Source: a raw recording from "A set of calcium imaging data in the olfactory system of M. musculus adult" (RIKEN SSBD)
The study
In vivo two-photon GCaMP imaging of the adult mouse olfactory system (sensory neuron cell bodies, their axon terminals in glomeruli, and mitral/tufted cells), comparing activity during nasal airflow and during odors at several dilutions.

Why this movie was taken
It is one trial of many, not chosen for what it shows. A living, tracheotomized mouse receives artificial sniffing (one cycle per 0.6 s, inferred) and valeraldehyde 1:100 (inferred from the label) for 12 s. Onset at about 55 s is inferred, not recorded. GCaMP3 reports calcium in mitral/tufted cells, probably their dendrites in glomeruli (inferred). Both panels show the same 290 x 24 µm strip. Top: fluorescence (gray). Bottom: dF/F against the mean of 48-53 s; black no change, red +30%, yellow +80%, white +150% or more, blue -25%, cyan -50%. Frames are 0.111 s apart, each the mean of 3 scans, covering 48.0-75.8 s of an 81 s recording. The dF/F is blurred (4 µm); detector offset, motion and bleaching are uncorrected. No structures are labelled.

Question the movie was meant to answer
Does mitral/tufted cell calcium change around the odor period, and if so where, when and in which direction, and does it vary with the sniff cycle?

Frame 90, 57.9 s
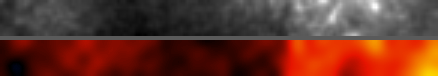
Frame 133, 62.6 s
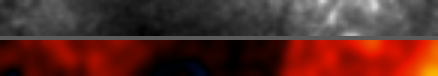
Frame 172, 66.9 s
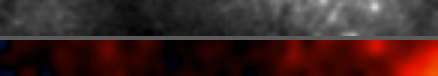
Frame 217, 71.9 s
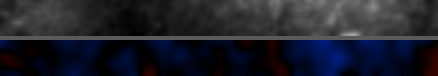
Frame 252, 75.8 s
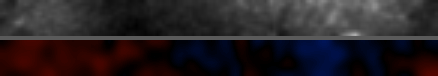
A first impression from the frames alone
After odor the tufts lose resting calcium and the airflow rhythm together, then recover on different clocks. Seen: both regions lie below their 48-53 s level at 67.8-69.4 s. The earlier measurements put them near -6 to -7% with no detectable 0.6 s rhythm. The far end is back at baseline with its swings by about 70.5 s; the bright region is still low with a half-size swing at 75.8 s. The far end is already below baseline at 67.1 s, about one missed sniff after its last response, so the depression may have built up during odor and been masked by odor-driven calcium. Inference: the same adapted sensory axons may carry airflow and odor drive, so odor would leave a glomerulus briefly unable to report airflow, for a time that grows with its response. Known from other work cited in the notes: suppressed mitral/tufted calcium usually accompanies reduced glutamate. A valve-related drop in airflow, lasting inhibition, after-hyperpolarization or focus drift remain possible.

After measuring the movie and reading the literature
After an odor, neighboring glomeruli resume airflow-following at different speeds
In 4 of 4 trials of one field of view, after a 12-second odor ended a strongly responding region of the mouse olfactory bulb fell below its resting calcium and almost stopped following the artificial sniffs, while a neighboring region kept a weakened rhythm and recovered within a few seconds.

The tests that would settle the cause could not be run: there is no recorded nasal flow, no blank valve switch, and no axon or glutamate signal. What follows is one field of view and one odor, in four trials.

Mitral and tufted cells follow nasal airflow even without odor. I asked what happens to that just after a strong odor stops, converting display colors back to percent change.

The drop in level is real in 4 of 4 trials. The right-hand region falls to -7.4 to -8.4% and the left to -3.2 to -5.5%; comparable baseline stretches never fall below -1.6%. The left is back near baseline by 69.4-70.3 s; the right does not return before the excerpt ends. Lateral motion is under one pixel and a bright static spot does not dim at that time, though sharpness on the right falls slightly.

The rhythm needs correcting. Just after odor the right keeps -2 to 11% of its baseline rhythm, but the left keeps 50-78%, with no overlap in 4 of 4 trials and correct phase on the left. The left therefore does not lose its rhythm. That helps the biology: sniffing went on. About three seconds later the left is at 83-139% and the right at 26-34%. A brief partial dip in flow may contribute early but cannot explain that gap. The same split appears in the unblurred gray images, so dF/F processing did not create it.

Are level and rhythm one thing? On the right they may be: each sniff leaves slowly decaying calcium, and losing the rhythm should lower the mean by roughly 8-13% for brief inputs (ratios), enough for the observed -8%. On the left the level falls more than its rhythm loss predicts. At the right edge the rhythm seems lost with the level above rest, but single trials there are too noisy to lean on.

The best reading is a region-specific, passing weakness of the calcium response to airflow. Adapted sensory neurons are a reasonable site, since peripheral adaptation after long odor is documented (PMC4585128), but lower mitral/tufted excitability or lingering inhibition fits nearly as well, and indicator nonlinearity may exaggerate the loss. Longer recovery after larger responses is not established; the weakly driven middle strip goes against it.

Suppression of odor-excited mouse glomeruli after offset is already published (PMC13066794). Left as new, so far as I could read, is the airflow rhythm weakening after odor and returning at different speeds in neighboring regions. The likely source paper, Iwata 2017, could not be read and may show it. A blank valve switch with recorded flow, at several dilutions, is the decisive experiment.

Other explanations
1. Valve-related fall in flow: contributor in the first 1-2 s about 15%, whole story about 3%. For: all regions weaken at offset. Against: left rhythm persists in phase and the right lags for 5 s after the left recovers.
2. Lingering inhibition or after-hyperpolarization: about 25%. For: the left's level falls more than its rhythm loss predicts; PMC13066794 argues for bulbar circuits. Against: nothing decisive.
3. Indicator nonlinearity: plausible contributor, untested. GCaMP3 reports small transients poorly when calcium is low (established knowledge), which could exaggerate the right's loss. It would still need a real fall in calcium first.
4. Motion, focus, gain, bleaching: about 3%. Lateral shift <=0.92 pixel (about 0.6 um), image correlation with baseline 0.981-0.995. Bright spot -0.2 to +6.4% at 67.8-69.5 s while the right drops 12-14% in gray values. Against my reading: right-hand sharpness falls about 6-9% in that window, and the spot reads -7.6% late in trial 30, so a small axial shift is not excluded; it would not by itself erase the rhythm.
5. Blood-volume absorption: about 3% (inference).
6. Residual odor or slow calcium at the right edge: likely there; it weakens the edge as evidence that level and rhythm separate.

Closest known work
NEAREST: PMC13066794 (passages opened). Same: mitral/tufted dendrites in mouse glomeruli, calcium imaging, odor-excited glomeruli suppressed after offset. Differs: GCaMP6f, awake, passive 5 s odors; passages read do not treat the sniff rhythm. Left as new: the airflow rhythm weakening after odor and returning at different speeds in neighboring regions.
PMC4585128 (opened): after 30 s odor, mitral/tufted odor responses fall for minutes while nerve stimulation still works. Differs: tests a second odor, not airflow.
PMC13116878 (opened): resting glomerular activity depends partly on airflow; summarizes Iwata 2017 as airflow responses in about 50% of glomeruli in axons and 80% in mitral dendrites. Differs: no post-odor rhythm in passages read.
PMC7378796 (opened): sniff-locking of axons and mitral/tufted cells without odor; no post-odor loss in passages read.
PMC8474650, PMC4672005, PMC3610170 (opened): adaptation or sniff-linked dynamics; no post-odor rhythm loss in passages read.
Patterson 2013 (PMC3761593), odor afterimages: not in the open collection.

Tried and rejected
Rejected: splices or duplicates; lateral motion or gain loss as the cause; complete stop of airflow; 'no rhythm' on the left; detrending choice.
Could the processing make it? Frames average 3 scans, giving about 5.4 samples per sniff, the same before and after odor. The result repeats in the unblurred gray panel, undone for gamma and without baseline-map division: at 67.7-69.5 s left 0.53-0.88, right -0.02 to 0.10. The right is not merely off-frequency: its largest amplitude at any 1.2-2.4 Hz is 0.37-0.63%. Unsubtracted detector offset shrinks percentages but not the rhythm shares. The excerpt ends at 75.8 s, so full recovery on the right is unseen.
Weakened on recheck: edge dissociation (noisy per trial); recovery time growing with response (middle strip). Corrected: pixel size in the motion figure, and the level prediction.
Not resolved: whether the depression built up during odor. Ten searches found no paper on loss of airflow rhythm after odor.

